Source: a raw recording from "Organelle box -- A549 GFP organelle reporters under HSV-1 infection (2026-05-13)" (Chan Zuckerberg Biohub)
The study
Live A549 human lung adenocarcinoma cells, each well carrying one GFP-tagged organelle marker, were left uninfected or given mCherry-tagged herpes simplex virus 1 (HSV-1) at MOI 3 and imaged on a spinning-disk confocal every 3 hours.

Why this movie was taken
It is one of 16 infected fields (well C4) for EEA1, an early endosome marker; 9 uninfected fields (well D4) are the control. Nobody chose it for what it shows. Four panels of one field: top left, GFP-EEA1 (the archive's maximum projection, which may not span the cells' whole depth); top right, label-free phase, reconstructed from brightfield, one plane; bottom left, the virus's mCherry, which fills infected cells, one plane; bottom right, Hoechst (DNA), one plane. Eight frames, at 0, 3, 6, 9, 12, 15, 18 and 21 h after virus was added; 0.352 µm per pixel. Cells can move, divide or detach unseen between frames. Fluorescence is reduced in size, with gamma 0.7 and fixed contrast; the brightest parts can saturate. Bleaching, drift and focus are not corrected. Fields of one well may overlap and are not independent replicates.

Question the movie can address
Do the EEA1 signal, virus signal, nuclei and cell shape change over 21 h after virus addition and, if so, when and in which cells?

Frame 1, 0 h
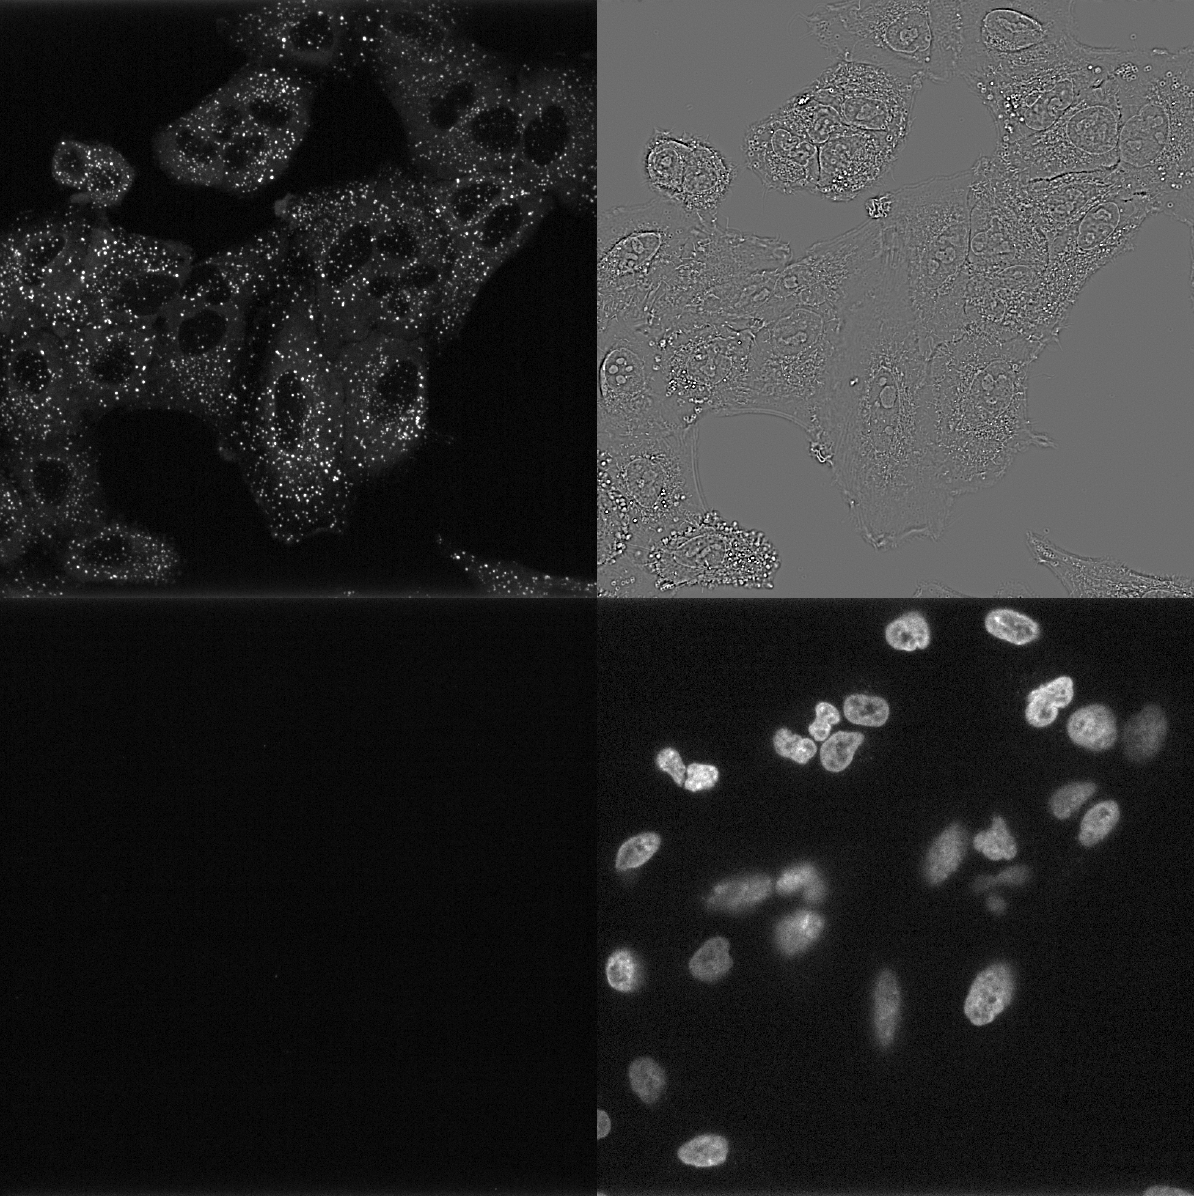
These A549 lung epithelial cells sort what they take up through early endosomes. EEA1 is a long coiled-coil tether recruited from the cytosol by Rab5-GTP and PI3P. It captures incoming vesicles for fusion, so each GFP-EEA1 spot marks an endosome membrane carrying those signals. Here hundreds of discrete puncta are scattered through the cytoplasm over a fainter haze, probably the cytosolic pool, and the nuclei stand out as dark gaps. The sorting system therefore looks dispersed and intact, though puncta number and brightness vary between cells before any infection is visible.

HSV-1 is known from other work to enter by fusion at the plasma membrane or after endocytosis, depending on cell type. It then sends its DNA into the nucleus, and later takes over host membranes to envelope and export new virions. The experiment asks whether early endosomes change as this proceeds.

No cell shows mCherry yet, as expected, because the reporter has to be expressed from the viral genome; the blank signal cannot tell us which cells have bound virus. The cells are spread in adherent islands, with nucleoli visible in many. Hoechst shows interphase nuclei, several of them lobed or closely clustered, so irregular nuclear shape already exists here and cannot by itself be taken as viral damage later.

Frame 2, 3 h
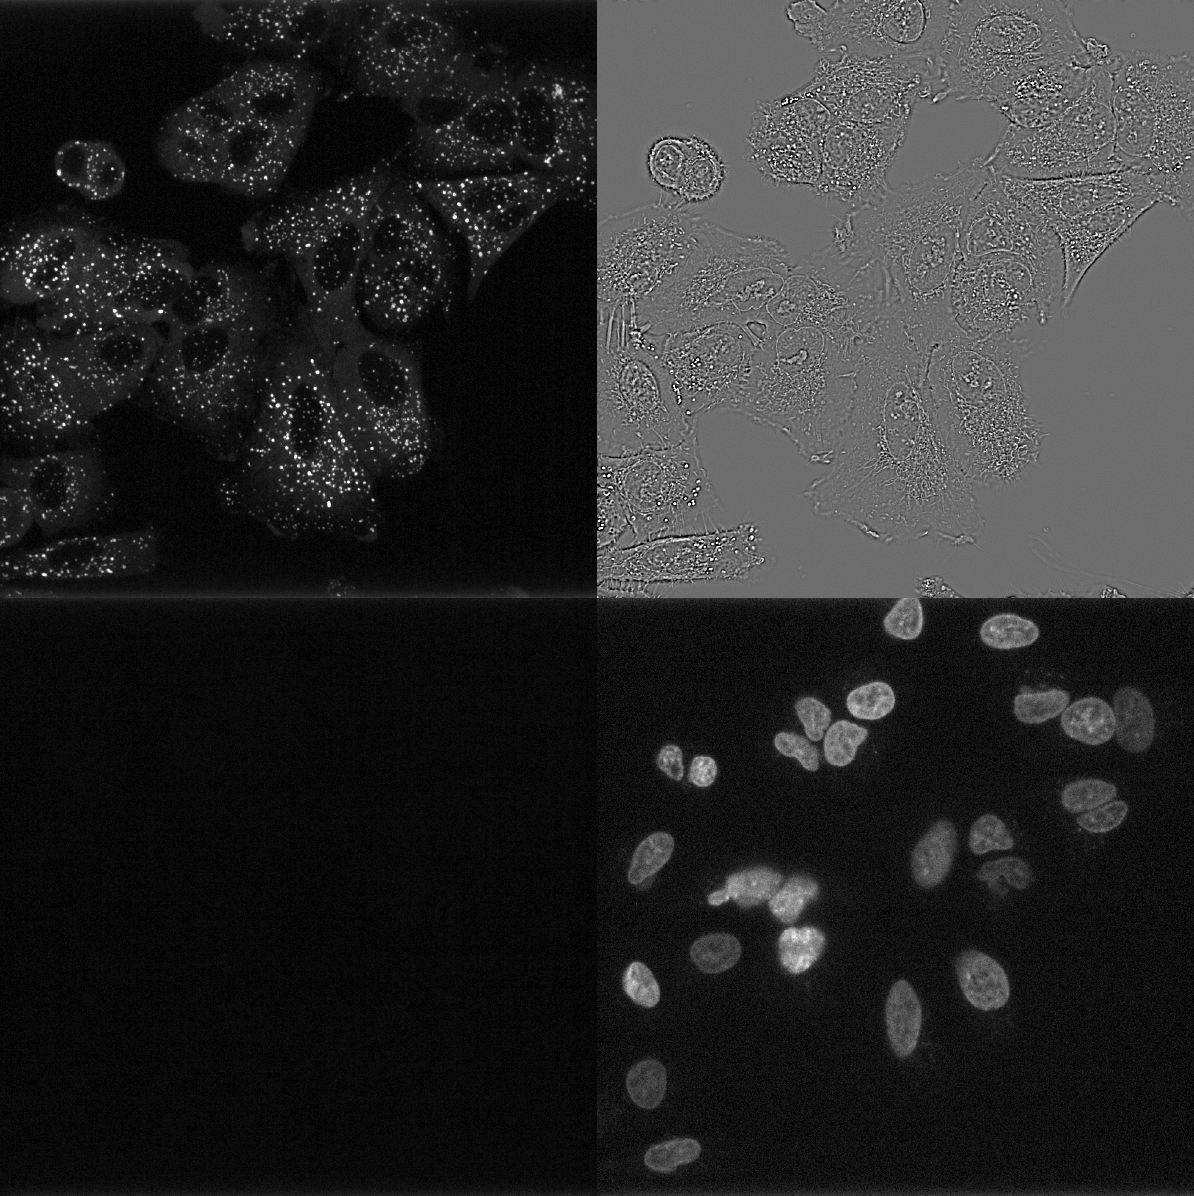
The infection has not produced detectable viral protein by 3 h: mCherry is still blank in every cell. That doesn't mean the virus is idle. In other HSV-1 infections, a tagged immediate-early protein shows from 2 to 3 h (PMC7948757), but this reporter must also be made and mature.

The early endosomes remain scattered, discrete puncta, so EEA1 is still being recruited to membranes. They are becoming slightly fewer and larger, most clearly in the large spread cell at the lower edge of the central island. Endosome fusion could do this. Two uninfected fields keep their density and show no enlargement over the same interval, so an early effect of infection is possible, though they come from another well.

The cells are also moving and reshaping. One at the island's right edge now draws out into a pointed tail, while the isolated two-nucleus body at upper left has rounded up and shows fewer puncta. Several nuclei look smoother and less lobed, though sharper focus contributes. Hoechst is dimmer in many nuclei; uninfected nuclei dim as well, so this need not be DNA loss.

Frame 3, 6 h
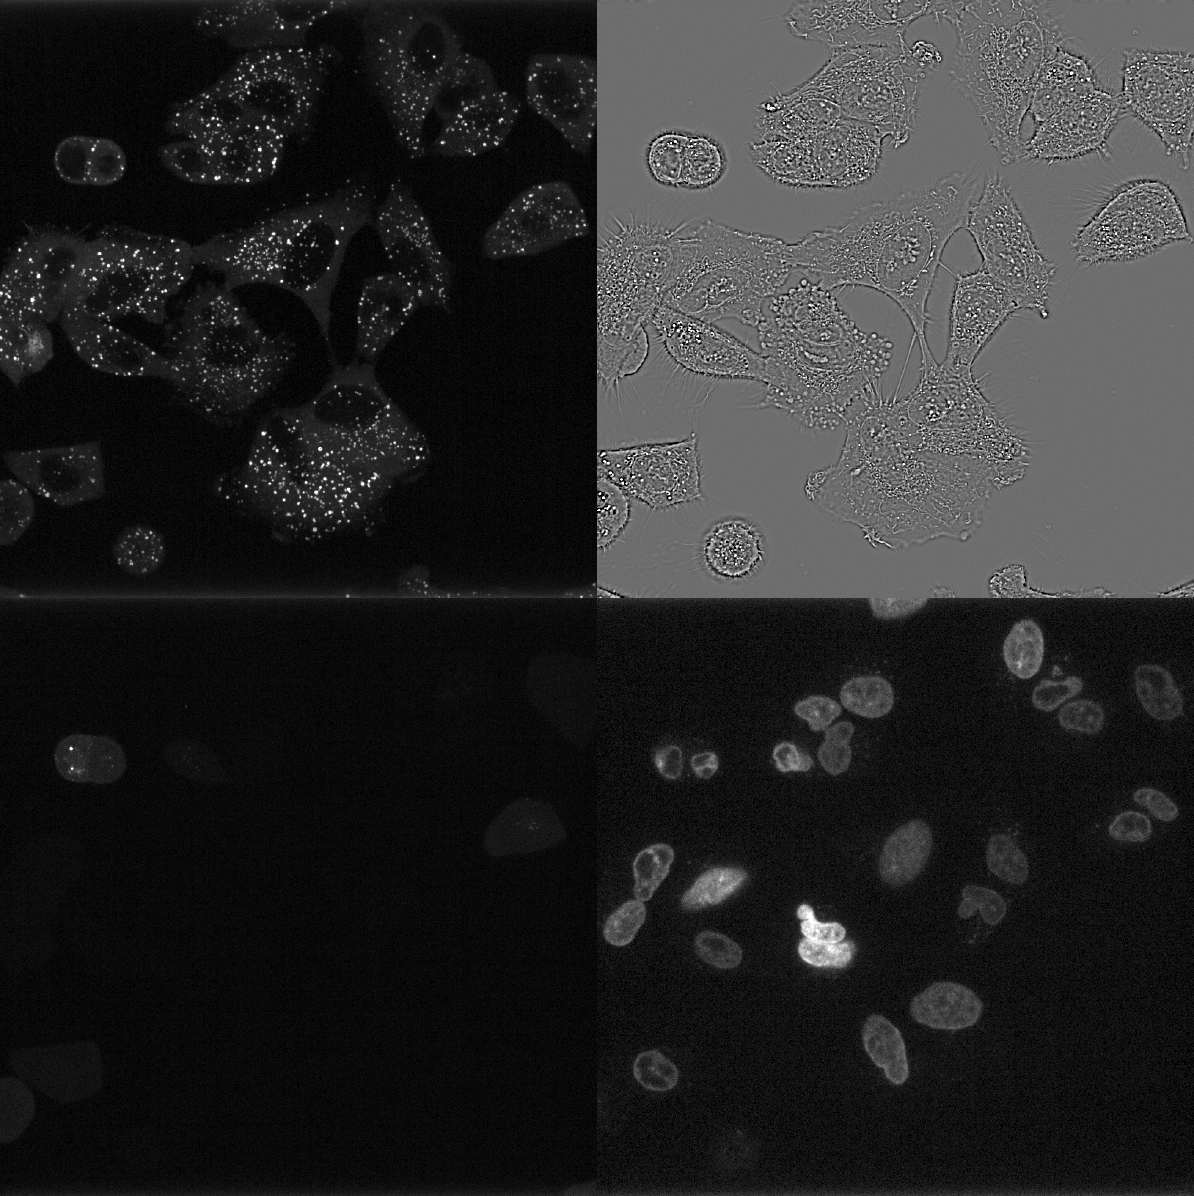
Viral gene expression has now become detectable, and it is uneven. mCherry is clearest in the rounded two-nucleus body at upper left and weaker in a few others, including one of the two joined cells in the detached right-hand body and cells at lower left. Differences in viral dose or in the timing of gene expression could explain this.

In several of these mCherry-positive cells, Hoechst has shifted from an even fill to a rim around a dark interior. This fits replication compartments pushing host chromatin outward, as known for HSV-1 (PMC6832731), though a single plane cannot prove it. Similar rims in barely positive cells suggest the reporter lags behind infection.

The islands are also loosening: cells retract, gaps open and thin fibres remain, while uninfected cells stay spread at this age. One central cell blebs, with compact, bright nuclei but no clear mCherry, so stress or early death is possible without detectable viral protein.

Early endosomes are thinning out across the field, to about three quarters of their starting density, including where mCherry is still undetectable; uninfected fields lose almost none. The loss is uneven: puncta are sparse in the lower-left positive cells but plentiful in the right-hand pair.

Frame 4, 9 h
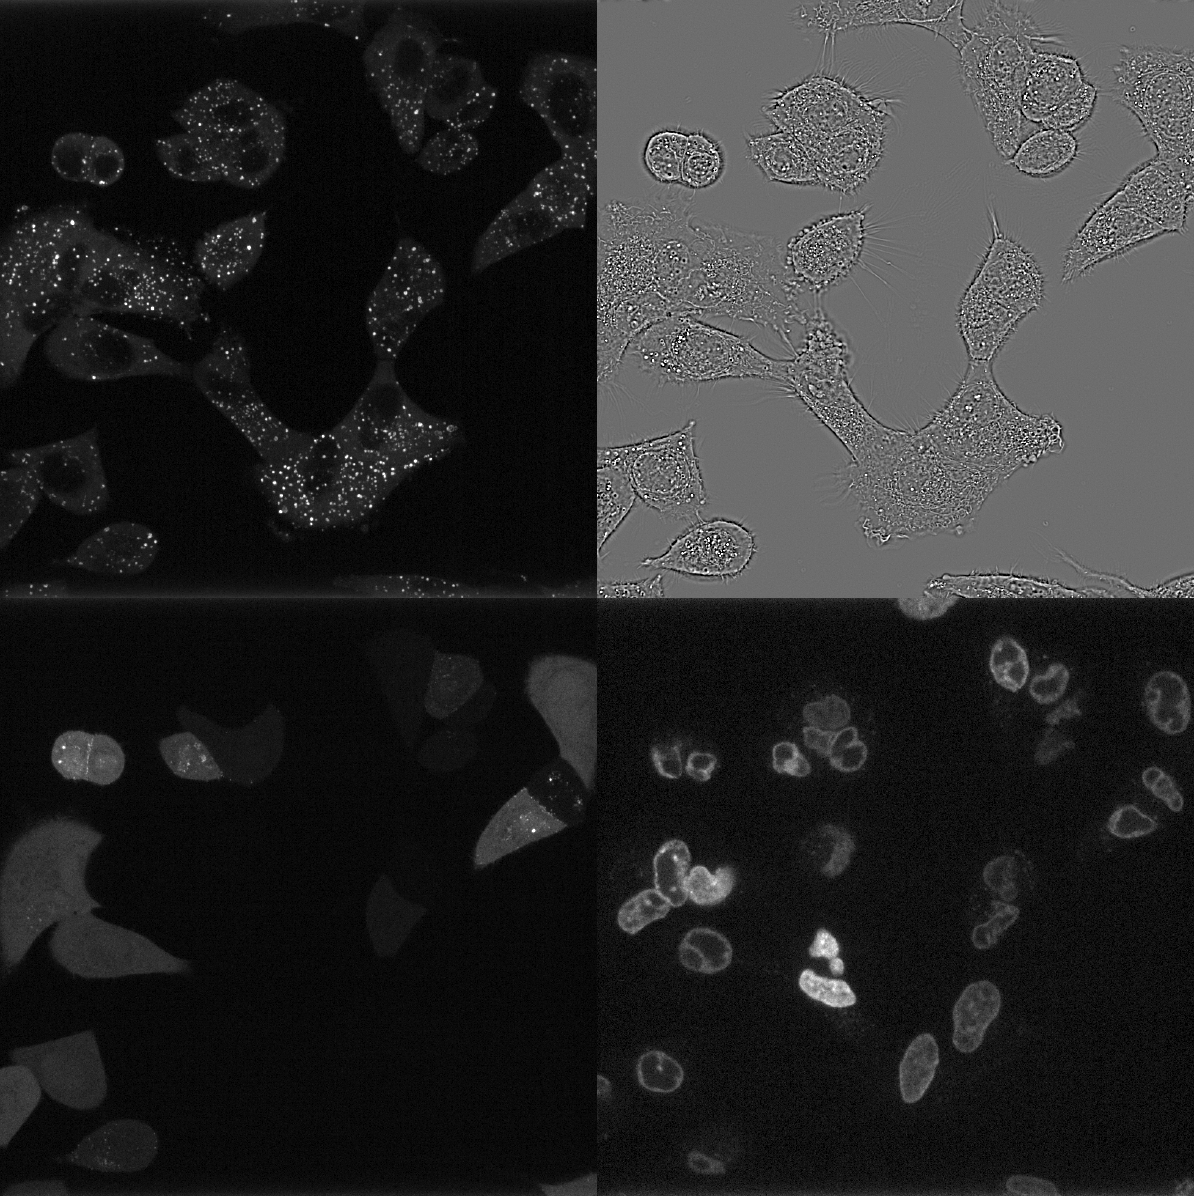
Viral expression has moved from a few cells to many. mCherry is now strong in the left-hand island, the lower-left cells, the right edge and the two-nucleus body, consistent with viral genes being switched on asynchronously.

Host chromatin is reorganising too: the nucleus of the elongated cell below the left island, even at 6 h, is now a thin rim around a dark interior crossed by a strand. This supports expanding replication compartments. Between two bright right-edge cells, a dim one holds small mCherry specks inside its nucleus.

The two large lower cells, still mCherry-negative, keep evenly filled nuclei and abundant bright EEA1 puncta, whereas puncta are sparse in several strongly positive cells. Endosome loss does not simply follow reporter level, however: in the left island the strongly positive cell keeps about two thirds of the puncta density of its mCherry-negative neighbour.

Retraction is not restricted to positive cells: the broad central cell has probably shrunk into a small body with retraction fibres, without clear mCherry. The blebbing cell also stays negative, its chromatin compact.

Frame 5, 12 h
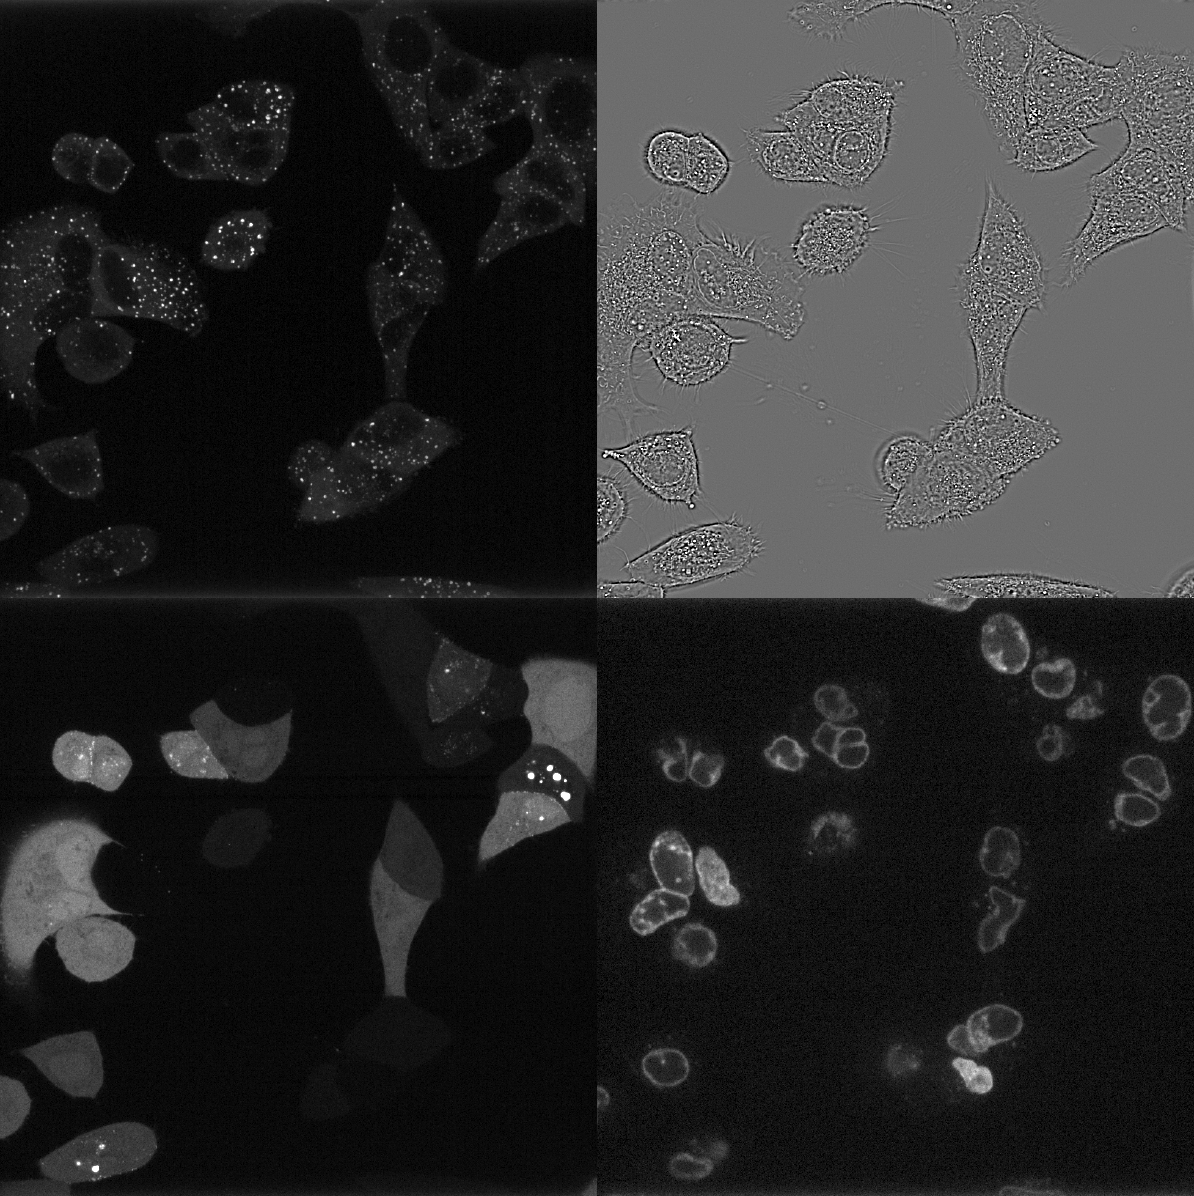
Early endosome loss now tracks infection more closely. The elongated cell below the left island has rounded up, with strong mCherry and a rimmed nucleus, and its EEA1 puncta have nearly gone. In the left and upper islands, mCherry-negative cells keep bright puncta beside positive neighbours with weaker ones. Bleaching alone would not produce that contrast, and uninfected fields keep their puncta density; reduced PI3P or Rab5 signalling, or less GFP-EEA1, might.

Expression has spread to both central-right cells and, faintly, to part of the lower cluster. There resolved puncta have fallen by about two thirds since 9 h while the cluster contracted, so the loss need not wait for strong reporter, although overlap hides some. Two rimmed nuclei, probably those of the two spread cells, now lie together. The small round body and the compact, bright nucleus alongside more likely come from the blebbing cell, which had more than one compact nucleus. Rounding isn't universal: upper-right cells have spread into contact.

The dim right-edge cell now carries mCherry bodies up to about 3 µm across, inside its rimmed nucleus and without EEA1 counterparts. They are nuclear accumulations of the reporter rather than endosomes or lysosomes.

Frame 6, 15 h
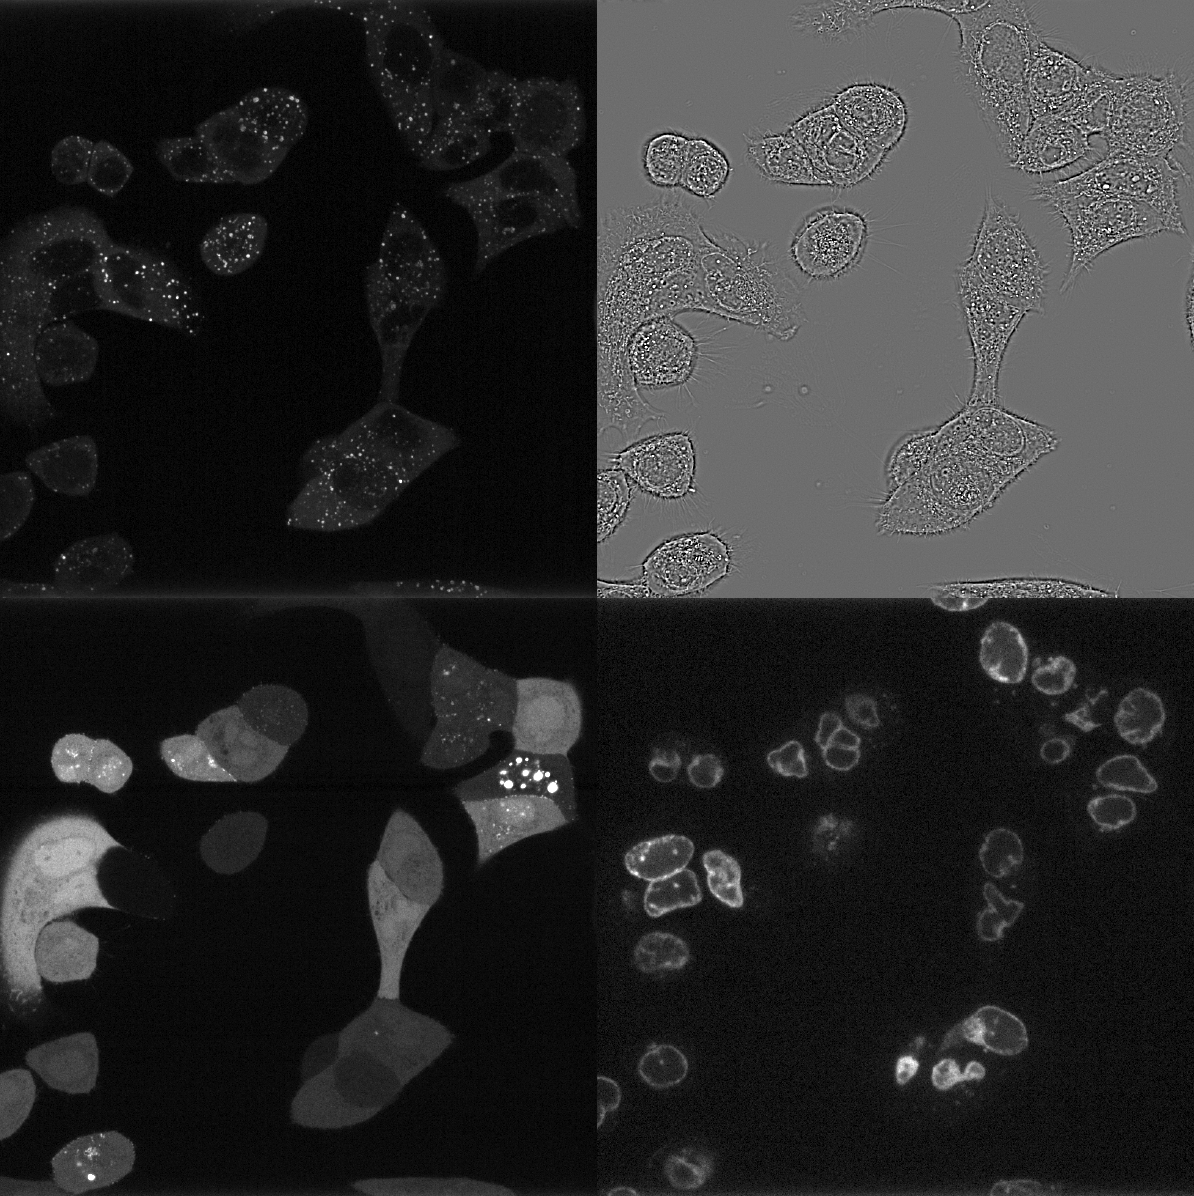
Viral expression is reaching the last cells. The formerly mCherry-negative cell in the upper island is now positive and rounder, yet keeps its EEA1 puncta. The left island's last negative cell is now faintly positive, about twice background and some fiftyfold below its bright neighbour. Its chromatin, evenly filled at 12 h, looks patchy and rimmed, and its puncta stay bright while the neighbour has lost more of its own. In these cells endosome loss therefore seems to follow reporter onset with a lag.

In the lower cluster, the large spread cell now shows one even mCherry level across a body containing two rimmed nuclei. The two spread cells have probably fused, although one could lie over the other. A dim round profile holding compact, bright chromatin lies within its outline, with about half its mCherry, and the small round body beside it is dimmer still. Enclosure or simple overlap would look alike. The small body has flattened, so its rounding was not terminal.

Upper-right cells that differed in mCherry now have nearly the same level. Fusion could mix their cytoplasm, but phase still outlines separate cells, so neighbours catching up is the simpler reading.

